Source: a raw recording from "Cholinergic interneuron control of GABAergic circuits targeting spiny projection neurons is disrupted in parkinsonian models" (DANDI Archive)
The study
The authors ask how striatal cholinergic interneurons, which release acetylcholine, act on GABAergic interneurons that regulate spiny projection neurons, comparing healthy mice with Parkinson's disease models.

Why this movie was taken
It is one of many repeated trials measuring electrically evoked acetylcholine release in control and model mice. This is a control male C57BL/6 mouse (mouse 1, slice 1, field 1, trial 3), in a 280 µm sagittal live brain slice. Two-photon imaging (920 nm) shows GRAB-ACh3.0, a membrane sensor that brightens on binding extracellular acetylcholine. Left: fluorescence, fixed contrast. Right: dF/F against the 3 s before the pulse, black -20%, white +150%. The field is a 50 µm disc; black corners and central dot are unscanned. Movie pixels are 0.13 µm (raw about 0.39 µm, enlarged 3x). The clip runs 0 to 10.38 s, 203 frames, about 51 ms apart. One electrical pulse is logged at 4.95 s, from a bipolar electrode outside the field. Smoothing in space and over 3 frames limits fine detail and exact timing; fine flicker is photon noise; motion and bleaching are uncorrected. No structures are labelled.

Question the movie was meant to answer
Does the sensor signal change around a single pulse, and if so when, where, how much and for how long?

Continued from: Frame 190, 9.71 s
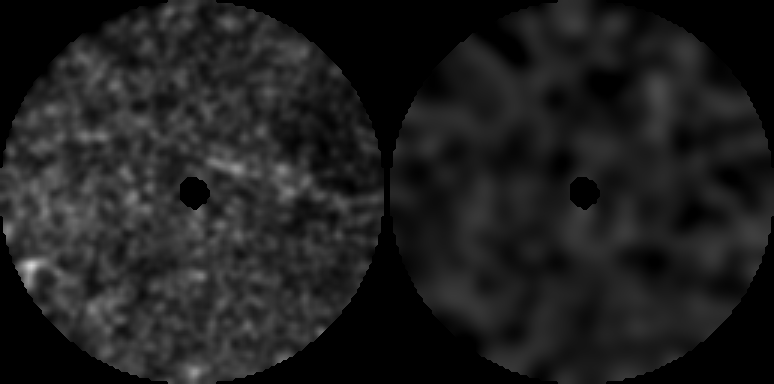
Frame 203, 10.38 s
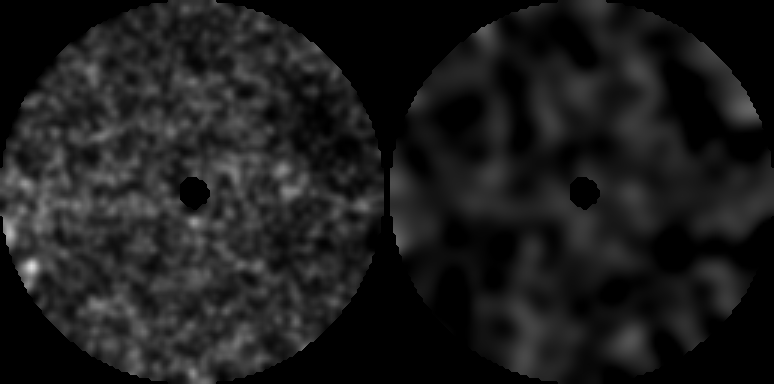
The striatal tissue ends the trial at rest, about 5.4 s after the pulse, with no second strong field-wide acetylcholine release. Averaged over the field, GRAB-ACh3.0 slides gently from about -1% to between -3 and -5% dF/F by the last frames. Other control slices end at similar levels, so bleaching or slow drift is likelier than a pause in cholinergic firing, though a small fall in resting acetylcholine would look the same. The wider scatter in the last frame probably reflects less smoothing at the end of the recording. A patch on the sensor-poor side at 10.07 s is gone by 10.17 s. Rises at 9.92 and 10.38 s fall near the same part of the sensor-poor rim, but low photon counts exaggerate dF/F there, so they are weak evidence for a local release site.

The thin line at 9.71 s soon breaks back into streaks and the rim spot looks compact again, so their changed shapes were probably noise or brief movement.

Overall, the trial fits one synchronous release from many cholinergic axons: a rise to roughly 100% dF/F within about 0.1 s, nearly even across the disc, then a decay with a time constant near 0.25 s. In other striatal slices, inhibiting acetylcholinesterase prolongs this sensor's evoked signal [PMC13449880], so the enzyme probably helped end it here, but without an inhibitor, or a receptor blocker to test autoreceptors, this movie cannot establish the mechanism.

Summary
Striatal cholinergic interneurons release acetylcholine from dense, overlapping axons, and GRAB-ACh3.0 brightens where the transmitter reaches sensor-bearing membrane. From 0 to 4.83 s the neuropil showed no release distinguishable from noise, only a slow slide of about 7%, shared with other control slices and probably bleaching or settling; sparse or tonic release could be hidden. A broad rise of about 20-25% dF/F appeared in the centre at 4.88 s, just before the logged 4.95 s pulse, because three-frame smoothing probably carried the response backward. The centre reached about 100% by 4.98 s and the rim about 94% by 5.04 s; the same rim lag in other control recordings supports scan timing rather than spread. This fits synchronous release from many cholinergic axons. The signal then decayed with a time constant near 0.25 s, to about 60% in the centre at 5.14 s, 35% at 5.29 s and 14% at 5.55 s. The field average was still about 8% at 5.70 s and within about 2% of baseline by 6.3-7.0 s. Acetylcholinesterase probably helped clear the transmitter, since inhibiting it prolongs this sensor's signal in other striatal slices [PMC13449880]; free acetylcholine probably fell sooner than the signal. No second strong release followed, but a weak, broad rise of about 5% peaked at 8.94 s, and the average slid to about -3 to -5% by the end.

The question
Yes. Acetylcholine sensor signal rises around the single pulse, and this movie answers clearly at the scale of the whole field. The rise starts around 4.88-4.93 s, occupies essentially the whole disc by 4.98 s, and peaks at 5.04 s at about 93% averaged over the field, with the centre near 100% at 4.98 s. It loses half its peak by about 5.2 s, more than 90% by 5.70 s, and its thin tail lasts a little over a second after the pulse. Frames before 4.88 s give the baseline, and those from about 6.3 s onward show the return. The answer is only partial for exact latency, sensor-limited decay and micrometre-scale sites, because of smoothing and noise. One control trial cannot show reliability, the clearance mechanism or a difference from Parkinson's models.

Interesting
1. Streaks bordering the sensor-poor area brighten strongly at 4.98-5.14 s, some reaching the top of the dF/F scale, then fade with the field. They stay in place throughout, so they may be sensor-bearing processes or membrane around a cell body or fibre bundle. Confidence is moderate that they respond, low about identity. A structural dye or cholinergic axon label, with averaged trials, would test this.

2. Acetylcholine rises almost evenly, without a lasting hotspot. Dense, overlapping axons firing together could blanket the neuropil even if each site's acetylcholine spreads only about a micrometre, as modelling and sensor work suggest [PMC8878708], so GABAergic interneurons throughout it might share the signal. Confidence is moderate at this resolution. Faster, unsmoothed imaging, weaker stimulation and acetylcholinesterase inhibition could separate dense release sites from spread.

3. A weak, uneven rise about 4 s after the pulse, strongest toward the sensor-poor side, exceeds any slow swing in the quiet before it. It might be sparse spontaneous release, but confidence is low, since illumination or focus could do the same. No clear pause-related dip follows the pulse, though a brief pause could hide beneath the sensor's tail. Cell-attached recording during imaging, repeated trials, and a muscarinic antagonist that blocks the sensor to reveal tonic signal, would help.

